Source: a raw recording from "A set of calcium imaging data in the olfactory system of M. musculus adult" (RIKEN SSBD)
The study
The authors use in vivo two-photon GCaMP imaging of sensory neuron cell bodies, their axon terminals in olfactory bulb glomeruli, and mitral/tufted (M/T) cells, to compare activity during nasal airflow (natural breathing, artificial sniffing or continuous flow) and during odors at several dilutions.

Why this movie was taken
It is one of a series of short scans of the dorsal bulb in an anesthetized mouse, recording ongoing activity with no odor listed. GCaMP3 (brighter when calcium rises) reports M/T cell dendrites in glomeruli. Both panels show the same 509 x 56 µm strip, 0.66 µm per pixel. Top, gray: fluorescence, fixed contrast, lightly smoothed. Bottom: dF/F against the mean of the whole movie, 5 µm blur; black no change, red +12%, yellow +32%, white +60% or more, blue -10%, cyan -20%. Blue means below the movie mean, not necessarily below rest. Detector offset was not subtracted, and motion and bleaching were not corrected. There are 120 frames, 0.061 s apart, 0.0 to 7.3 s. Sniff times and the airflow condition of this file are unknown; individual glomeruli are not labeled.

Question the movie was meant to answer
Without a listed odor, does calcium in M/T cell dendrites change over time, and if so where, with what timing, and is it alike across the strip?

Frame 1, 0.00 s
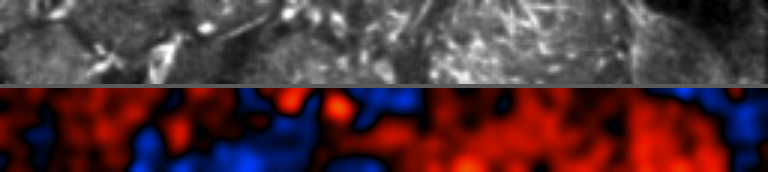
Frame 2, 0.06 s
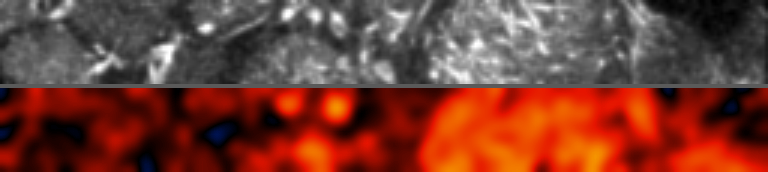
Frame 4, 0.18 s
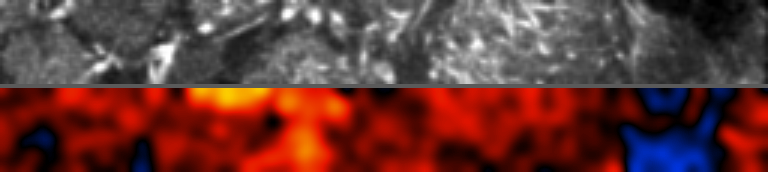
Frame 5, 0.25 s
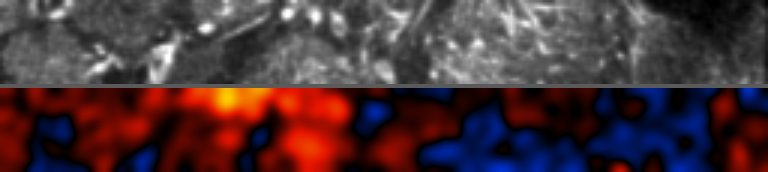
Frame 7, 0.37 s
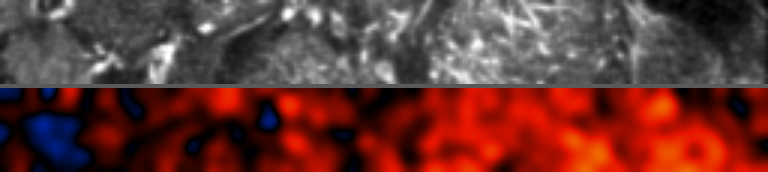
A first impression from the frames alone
Adjacent glomeruli keep a fixed phase order while their response sizes vary independently. M/T dendrites of the smooth neighbour rise and fall about one 61 ms frame before those of the meshed glomerulus, cycle after cycle. At 6.63 s and 7.30 s the neighbour is raised up to the border while the meshed glomerulus is low. At 1.23, 2.88, 3.31 and 4.36 s the meshed glomerulus is still level or high while the neighbour has already dropped. Strength does not follow order: the neighbour weakens at about 3.2-4.4 s and recovers, while the meshed glomerulus is weak at 5.70 s when the neighbour is strong. Both glomeruli lie on the same scan lines, so row-by-row scan delay cannot produce the offset. Inference: each receptor input has its own airflow phase, set by epithelial position, mechanosensitivity or local circuit latency, and this phase is more stable than its gain. That would give downstream cells a timing code without odor.

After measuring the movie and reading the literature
Neighboring smell-bulb glomeruli pulse with a fixed delay
In an anesthetized mouse given no listed odor, two touching glomeruli brighten about three times a second, and in 20 of 20 cycles of one movie one of them was about 55-60 ms ahead of the other; why is untested, and the claim that their response sizes vary independently is not shown.

The missing tests come first. These files hold no breathing trace, naris block, receptor-axon recording, red channel or second recording of this field. Why the two glomeruli differ is therefore untested.

What is seen is clear but narrow. Without a listed odor, output-neuron dendrites in two touching glomeruli rise and fall at 2.84 Hz, and the smooth glomerulus leads the meshed one in 20 of 20 cycles of one 7.3 s movie. Scan delay is real, 1.5-1.9 ms per row, but with matched rows the lead is still 51-61 ms. The mesh's two halves differ by 6 ms, and the phase steps at the border within about 16 µm. Motion is negligible, and the lag does not depend on how gray values are decoded. The display's spatial blur would soften a border and cannot create a step. Dividing by the movie mean changes size, not timing. The high-pass filter has no phase shift, and per-cycle fits to unfiltered traces give the same order.

The rest of the claim fails. Amplitude correlation between the glomeruli has a 95% interval of -0.40 to 0.74, so independence is not shown. The named weak epochs are mainly shifts of mean level. Lag scatter is 0.23 radians, equal to the combined amplitude scatter and larger than a constant-phase model gives. Phase is not shown to be steadier than gain.

Other measurements limit the interpretation. A 100 ms low-pass version of the neighbor fits the mesh slightly better (R2 0.85) than a 60 ms delay (0.81), so slower calcium in the mesh, without later input, remains possible. The mesh's larger second harmonic and later rise argue against it. Of three other movies, one shows a clear step in a touching pair (147 ms, 20/21 cycles), one shows a non-touching pair 27 ms apart (19/20) but weak or absent order elsewhere, and one is saturated. In the main strip, other glomeruli barely follow the rhythm or hold a loose phase.

The best explanation is ordinary: glomeruli share a breathing-like drive and each has its own phase. Respiration is inferred from the rate. Input latency, response duration, mitral/tufted mix, ambient odor and mechanosensitivity remain undecided; a downstream code was not tested.

The record names no paper. The probable source, Iwata et al. 2017, names mechanosensory phase coding in its title but could not be read. The nearest opened paper, PMC7378796, plots baseline sniff phases for receptor-axon glomeruli and for tufted and mitral cells. What remains new is one well-resolved example of a touching dendritic pair.

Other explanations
1. Slower indicator, calcium clearance or longer bursts in the mesh, with no later input: about 30% as main cause. Filtering the neighbor's trace with a 100 ms single pole fits the mesh with R2 0.85, slightly better than a pure 60 ms delay (R2 0.81). Against it: the filter would shrink the second harmonic ratio from 0.11 to about 0.06, but the mesh has 0.15, and half-rise is the most shifted point, 74 ms versus 41 at peak. Not excluded.
2. Different mitral:tufted dendrite mix: about 25% as a contributor. Baseline sniff phase differs between these cells (PMC7378796). Not testable here.
3. Ambient odor rather than mechanosensation as drive: about 25%; not testable.
4. Scan-line delay as whole cause: about 3%. It is real but leaves 51-61 ms on matched rows.
5. Motion, pulsation or laser flicker: about 3%.
6. Isotropic fluctuation instead of 'phase steadier than gain': preferred, since phase and amplitude scatter match.
The percentages overlap: 1-3 can act together.

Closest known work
Nearest opened: PMC7378796. Two-photon GCaMP6f in anesthetized and awake mice; nearly all receptor-axon glomeruli are sniff-locked at baseline, preferred phases are plotted, and tufted and mitral cells differ. Same: baseline sniff phase by unit. Left as new: one touching M/T dendritic pair with a phase step resolved over about 16 µm, a new example and not a new phenomenon.
- Iwata et al. 2017: probable source, no PMC id found, not opened.
- PMC13116878 (opened): glomerulus-specific basal activity affected by airflow; slow levels, not phase.
- PMC8059884 (opened): latency differences between glomeruli, consistent across inhalations, in glutamate signals on M/T dendrites; odor-evoked.
- PMC6397951 (opened): glomerulus-specific onset latency in juxtaglomerular cells; odor-evoked.
- PMC6597857 (opened): clean-air responses in 22/231 superficial tufted and 0/89 mitral cells; slow artificial inhalation.
- PMC3610170 (opened): sniff-locked M/T imaging; no adjacent-pair phase in the passages read.
- PMC12236928 (opened): odor-evoked latency order in awake mice.
- PMC5179112 (abstract only): respiration-locked M/T activity without odor.

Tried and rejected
- Scan delay as whole cause: rejected.
- Intensity decoding: exponent 1.0-1.6 does not change the lag.
- Pure delay versus low-pass: not separated; the low-pass fit is slightly better, the harmonics disagree. My earlier 10% for slow kinetics was too low.
- Amplitude independence: not established.
- Phase steadier than gain: scatter is equal, and lag scatter exceeds a constant-phase model.
- Same pair in other files: mean images do not match (r at most 0.14).
- Movie 05 region A (SNR 1.4) not counted. Several movie 18 pairs show no order: 10/20 and 12/20.

